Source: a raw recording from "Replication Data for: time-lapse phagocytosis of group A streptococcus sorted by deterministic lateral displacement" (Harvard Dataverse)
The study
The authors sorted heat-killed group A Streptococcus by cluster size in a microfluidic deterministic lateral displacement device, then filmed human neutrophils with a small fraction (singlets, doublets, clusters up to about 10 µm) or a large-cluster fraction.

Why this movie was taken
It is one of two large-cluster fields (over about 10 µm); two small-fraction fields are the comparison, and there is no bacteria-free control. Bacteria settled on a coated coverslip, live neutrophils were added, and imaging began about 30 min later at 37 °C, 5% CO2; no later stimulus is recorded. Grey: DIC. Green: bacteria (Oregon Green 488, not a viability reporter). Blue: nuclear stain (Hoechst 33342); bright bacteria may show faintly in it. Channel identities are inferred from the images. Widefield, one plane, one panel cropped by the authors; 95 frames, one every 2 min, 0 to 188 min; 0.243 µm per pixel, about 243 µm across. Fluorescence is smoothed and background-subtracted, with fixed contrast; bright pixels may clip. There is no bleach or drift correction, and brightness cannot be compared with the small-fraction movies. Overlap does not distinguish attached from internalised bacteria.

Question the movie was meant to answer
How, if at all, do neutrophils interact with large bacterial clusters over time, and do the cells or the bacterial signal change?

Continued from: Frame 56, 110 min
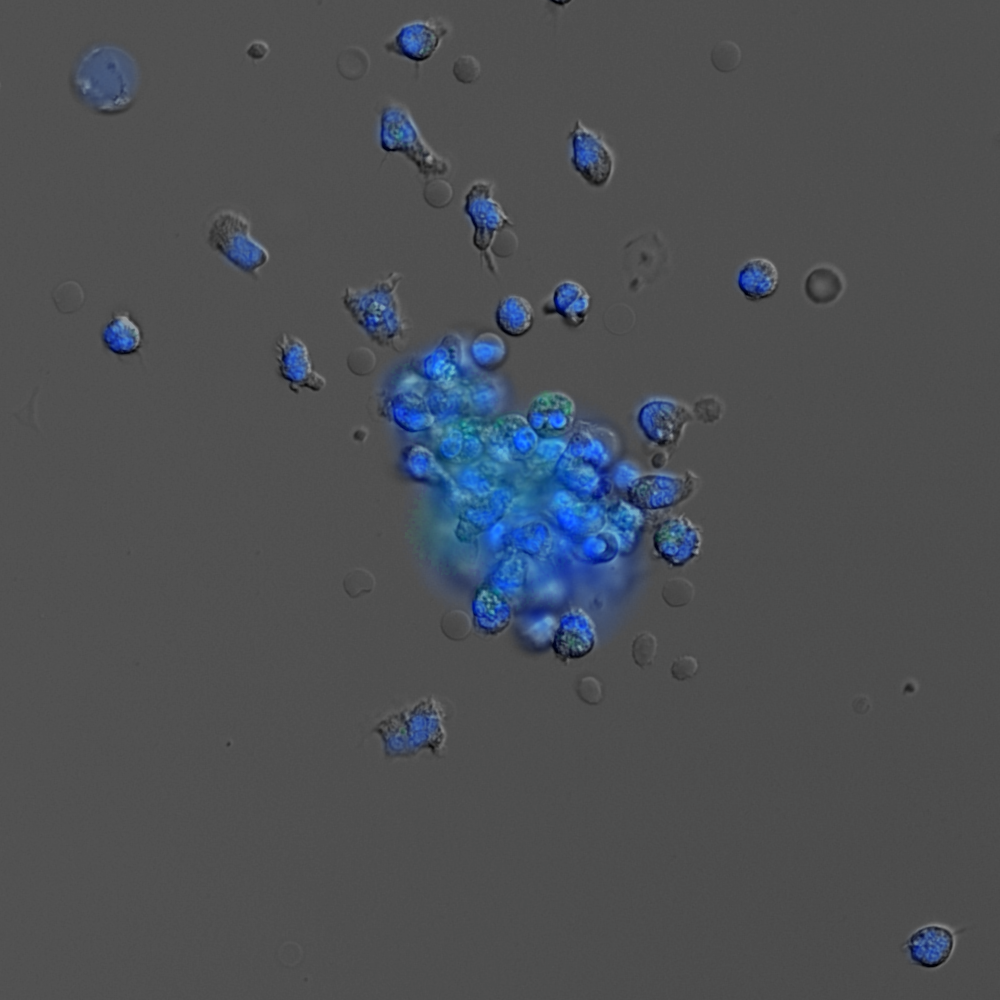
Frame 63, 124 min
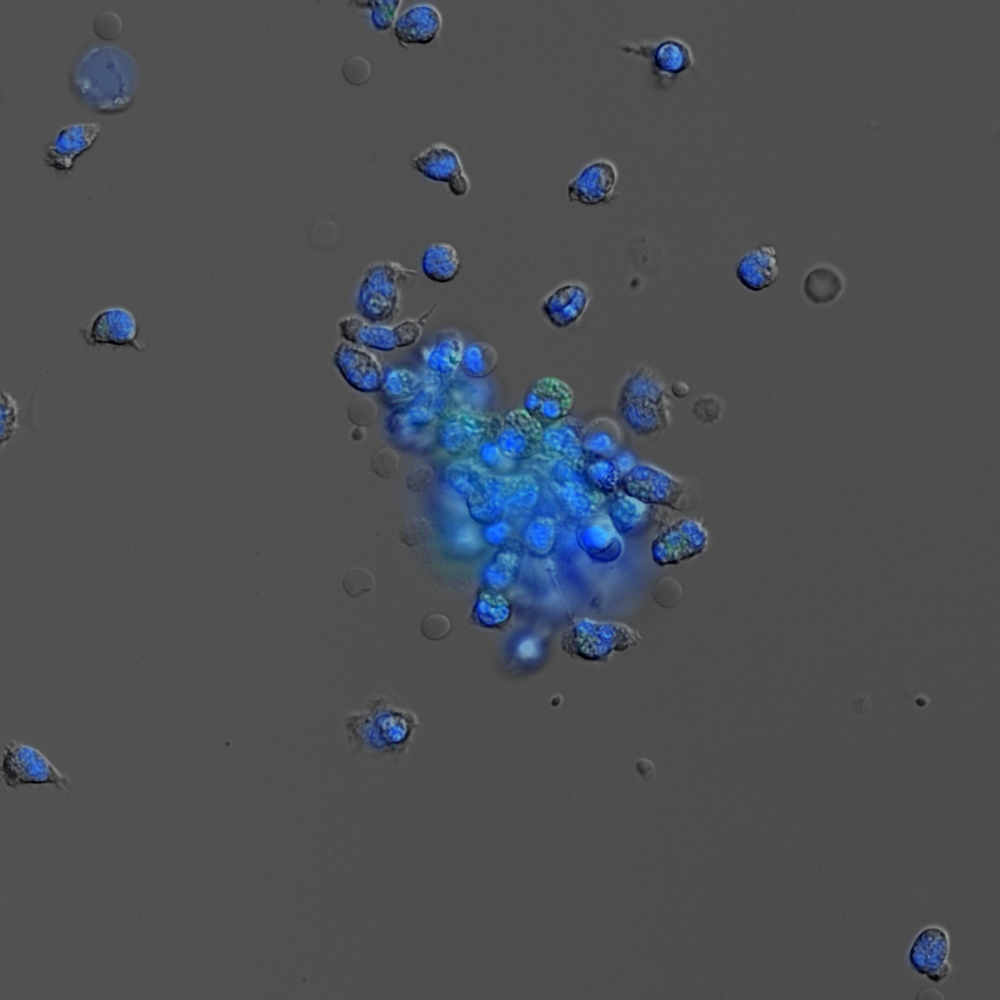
The neutrophils regather at the upper left corner, so the earlier outflow there was partly reversible. The spiky cell that had left the flank touches the pile again by 112 min and holds on by a narrow process until 120 min. By 124 min a third cell, probably from the group above, lies between it and the ruffled neighbour.

The upper carrier keeps moving away, with a distinct Oregon Green spot at its rear at 112-116 min. A speck-bearing cell at the upper border by 124 min, about 80 µm from the pile, is probably the same one, supporting dispersal, though the bacteria may be attached.

The lower speckled cell stretches far outward at 122 min, then lies broadly beyond the rim at 124 min, apparently tethered by a thin thread.

Beside the unchanged uptake candidate, a second rounded cell now shows Oregon Green granules around its nucleus. On the lower right flank, a smooth round body appears to enlarge, but it is probably a neutrophil with a bright, compact nucleus overlapping a red cell that has been lodged there for over an hour, rather than a single cell swelling as it dies.

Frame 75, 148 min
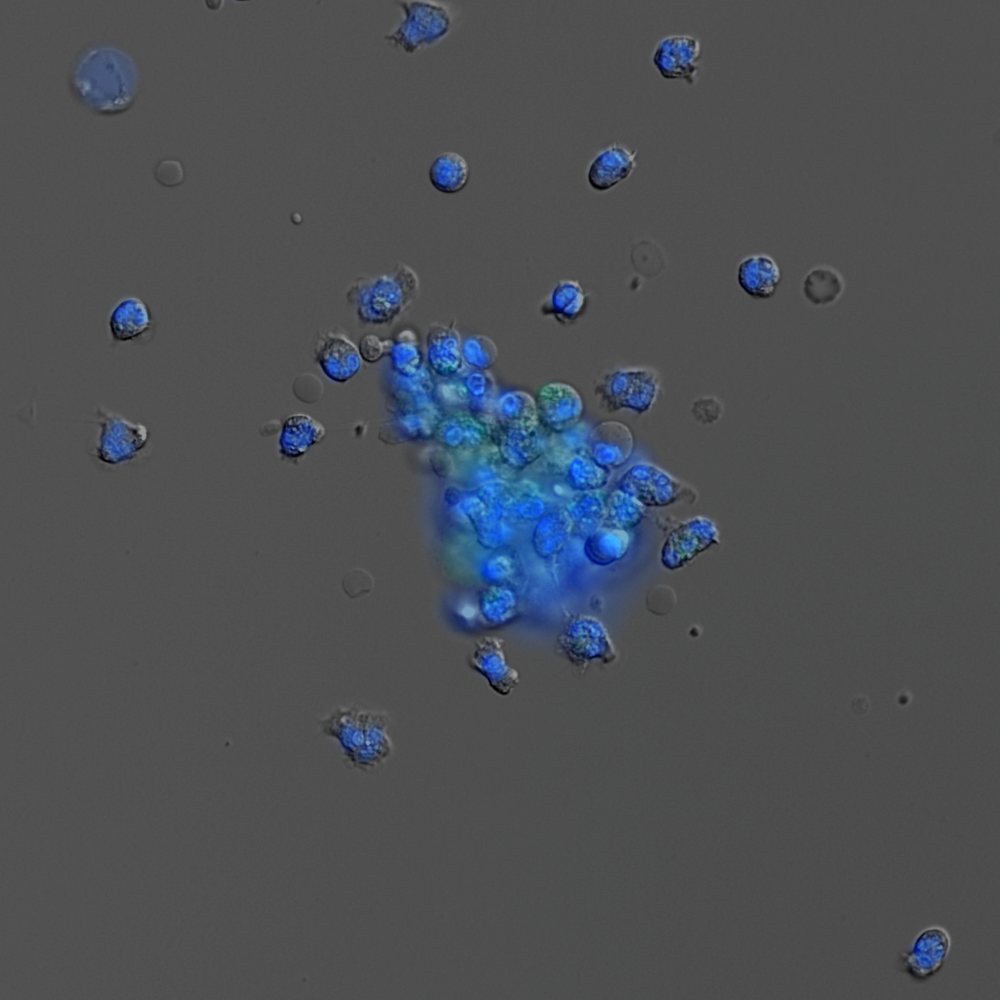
Most free neutrophils are now arrested, although they still ruffle and bleb. At least four to the right of and above the aggregate end within about 6 µm of where they were at 124 min. This completes a gradual slowing: about eight in ten keep their place over 2 min, against half to two-thirds around 80-120 min and one in eight at the start. In other work, GRK2-driven receptor desensitisation stops mouse neutrophils in swarms (PMC9038224); weaker gradients, firm adhesion or imaging stress could also do it here.

The aggregate stays about 80 µm long, with exchange at its rim. One upper-left neutrophil probably joins by 136 min, while another lies against the left flank at 144 min and stands clear by 146 min. The stretched lower speckled cell rounds up by 132 min beside the pile, so it again fails to disperse.

The uptake candidates keep granular Oregon Green, so clearance looks incomplete. In the main one, two bright nuclear bodies give way between 146 and 148 min to one broader, dimmer mass, perhaps chromatin beginning to loosen. A pale cell nearby is ballooned around a compact nucleus. Nucleus-free blebs project from the upper left corner from about 138-140 min, but a free neutrophil above sprouts large blebs at 132-140 min and is round again by 142 min, so blebbing need not mean death.

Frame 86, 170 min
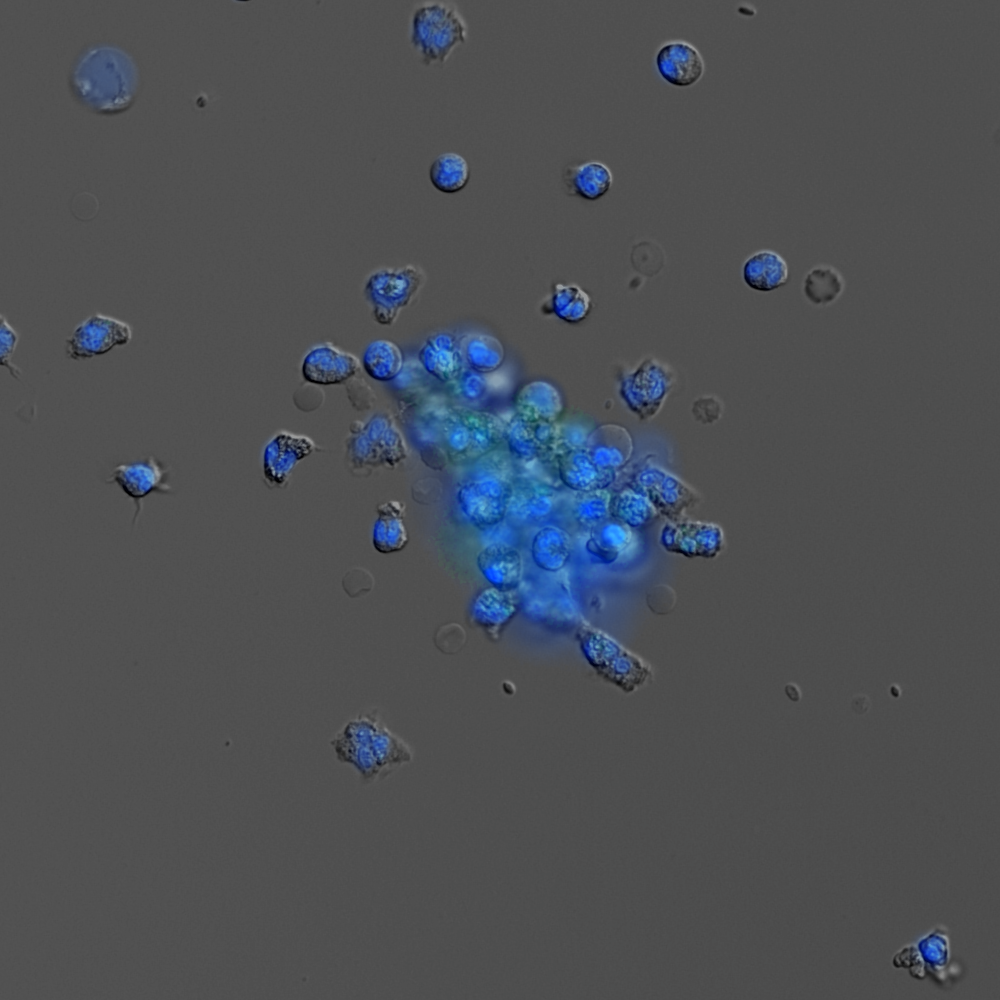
The neutrophils at the aggregate's left side are loosening outward, while most free cells to the right of and above it stay near their places. From 152 min, a ruffled cell spreads from the left flank; it stands clear by 170 min after contacting a free neutrophil. That free cell had been linked to the pile by a thin thread, probably a membrane tether. The upper-left blebs are gone by 152 min, so they too were reversible.

Motility is not lost everywhere: one neutrophil rounds the lower-left edge, ending about 41 µm from its start without joining. The lower speckled cell again stretches outward but remains attached, and the right-flank carrier keeps its Oregon Green.

The main uptake candidate becomes smoother from about 154 min, its lumpy nuclear signal spreads into a diffuse Hoechst veil by about 160-170 min, and its Oregon Green granules now lie mostly at its lower side. Its outline stays sharp during the early part of this, which argues against focus alone. Lost lobes, spreading chromatin and rounding also precede trap release in stimulated human neutrophils (PMC6138659), but necrosis could look similar and no rupture is seen. The neighbouring ballooned cell has not visibly ruptured either.

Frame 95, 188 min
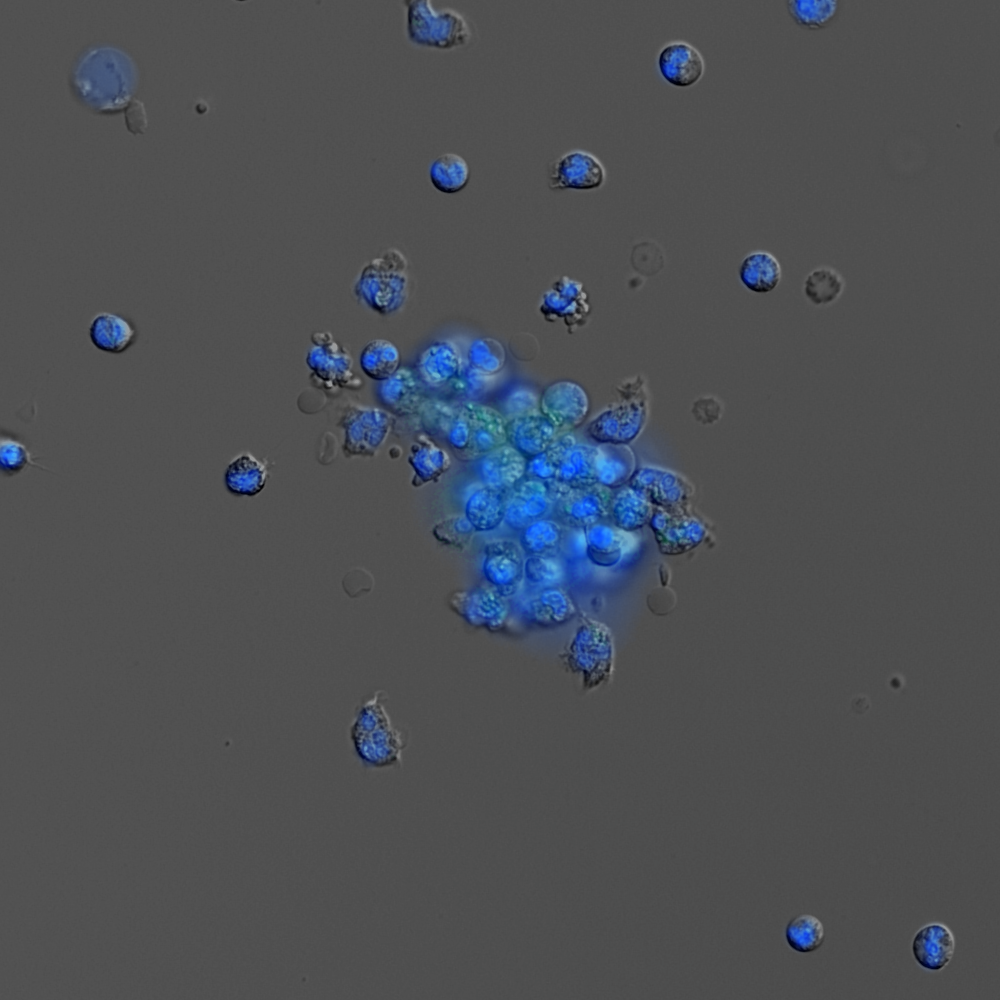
The neutrophils still hold the aggregate together, but several around it are becoming blebby. The speckled right-flank carrier, smooth until 172 min, breaks out in clustered blebs at 174 min and stays blebby while keeping its Oregon Green. The cell above the pile and one at its upper left sprout grape-like blebs, prominent by 180-188 min. They may be dying, yet a blebbing cell at the lower right was smooth again by 176 min, so pressure-driven membrane detachment can reverse.

Rim exchange persists. A left-flank cell moves up beside the pile by about 176 min and lingers, while one at the upper right closes in and presses against it. The lower speckled cell recoils, then extends outward again by 188 min.

The main uptake candidate keeps its smooth outline, diffuse Hoechst and Oregon Green, making chromatin loosening more plausible than a brief focus shift; neither it nor the ballooned neighbour has ruptured. A swollen Hoechst-positive body sweeps past at nearly 40 µm/min, probably a drifting dead cell.

By the end, Oregon Green granules persist in several cells' outlines. The neutrophils have built a lasting aggregate and probably redistributed bacteria, but complete clearance is not shown.

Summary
Neutrophils crawl by actin-driven protrusion and rear contraction, and respond to bacterial and neighbour-derived signals. Here they gathered around a bacterial target too large for one cell. At 0 min, eight to ten already surrounded it in an aggregate about 45 µm across. Further cells probably joined, and cells within the pile spread or came into focus, giving about 80 µm and perhaps thirty visible bodies by 40 min. Size then held while neutrophils joined, left and sometimes returned. A bacteria-free gathering dissolved by about 20 min, so contact between neutrophils alone did not sustain that group.

The Oregon Green total fell steeply, to roughly a third by 12 min and a tenth by 30 min, then slowly, while speckles persisted within individual cell outlines. Some speckled cells left, probably from 54 min and more clearly from about 90 min; others stretched outward and recoiled. Free neutrophils slowed gradually from the first half hour, and by about 130-148 min most had nearly stopped travelling. By 188 min several were round or blebbing. The aggregate and some bacterial signal remained, and no released DNA strands were seen.

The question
The movie answers partly. Neutrophils form a lasting, multicellular aggregate around the bacteria and exchange cells at its rim (0, 54, 82, 188 min). Recruitment is supported by individual tracks (44-52 and 76-84 min), but chemotaxis is unproven because headings were mixed. The bacterial signal changes from broad glow to cell-associated granules (0, 54, 100, 188 min), suggesting piecemeal uptake or attachment. The other large-cluster field dims similarly, whereas settled bacteria in the small-fraction fields lose only about a quarter over some 105 min. Bleaching alone is therefore unlikely if exposures were alike; acid quenching after uptake and focus remain, and neither killing nor clearance can be read. Cells also become less motile and some swell or bleb. Free cells in the small-fraction fields settle sooner, so slowing does not require a large cluster, and without a bacteria-free control it cannot be attributed to bacteria.

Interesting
1. Neutrophils may disperse bacteria. A speckled cell detached at 98 min and was probably about 80 µm away by 124 min; another left the lower left by 90 min, and its speck stayed with a cell tens of micrometres outside the pile to about 120 min. Departure is fairly secure; internalisation is not, and identity is less certain later. Faster confocal tracking with an outside-only bacterial stain would test this.

2. Free neutrophils slow gradually. The share keeping its place over 2 min rose from about one in eight at first to about half by 82-96 min and eight in ten after 130 min. The slowing is clear; receptor desensitisation (shown for mouse swarms, PMC9038224), fading gradients, firm adhesion or phototoxicity are guesses. Bacteria-free and low-light controls, then fresh chemoattractant, would separate them.

3. A bacteria-laden neutrophil may loosen its chromatin without rupturing. Two nuclear bodies, present from about 78 to 146 min, merged at 148 min and gave way to diffuse Hoechst by 160-170 min, persisting at 188 min. This resembles early trap-forming neutrophils (PMC6138659), but confidence is moderate to low, because necrosis, focus or overlap could contribute. Z-stacks with an impermeant DNA dye, annexin V, citrullinated histone staining and caspase or PAD4 inhibitors could distinguish apoptosis, necrosis and trap-like death.

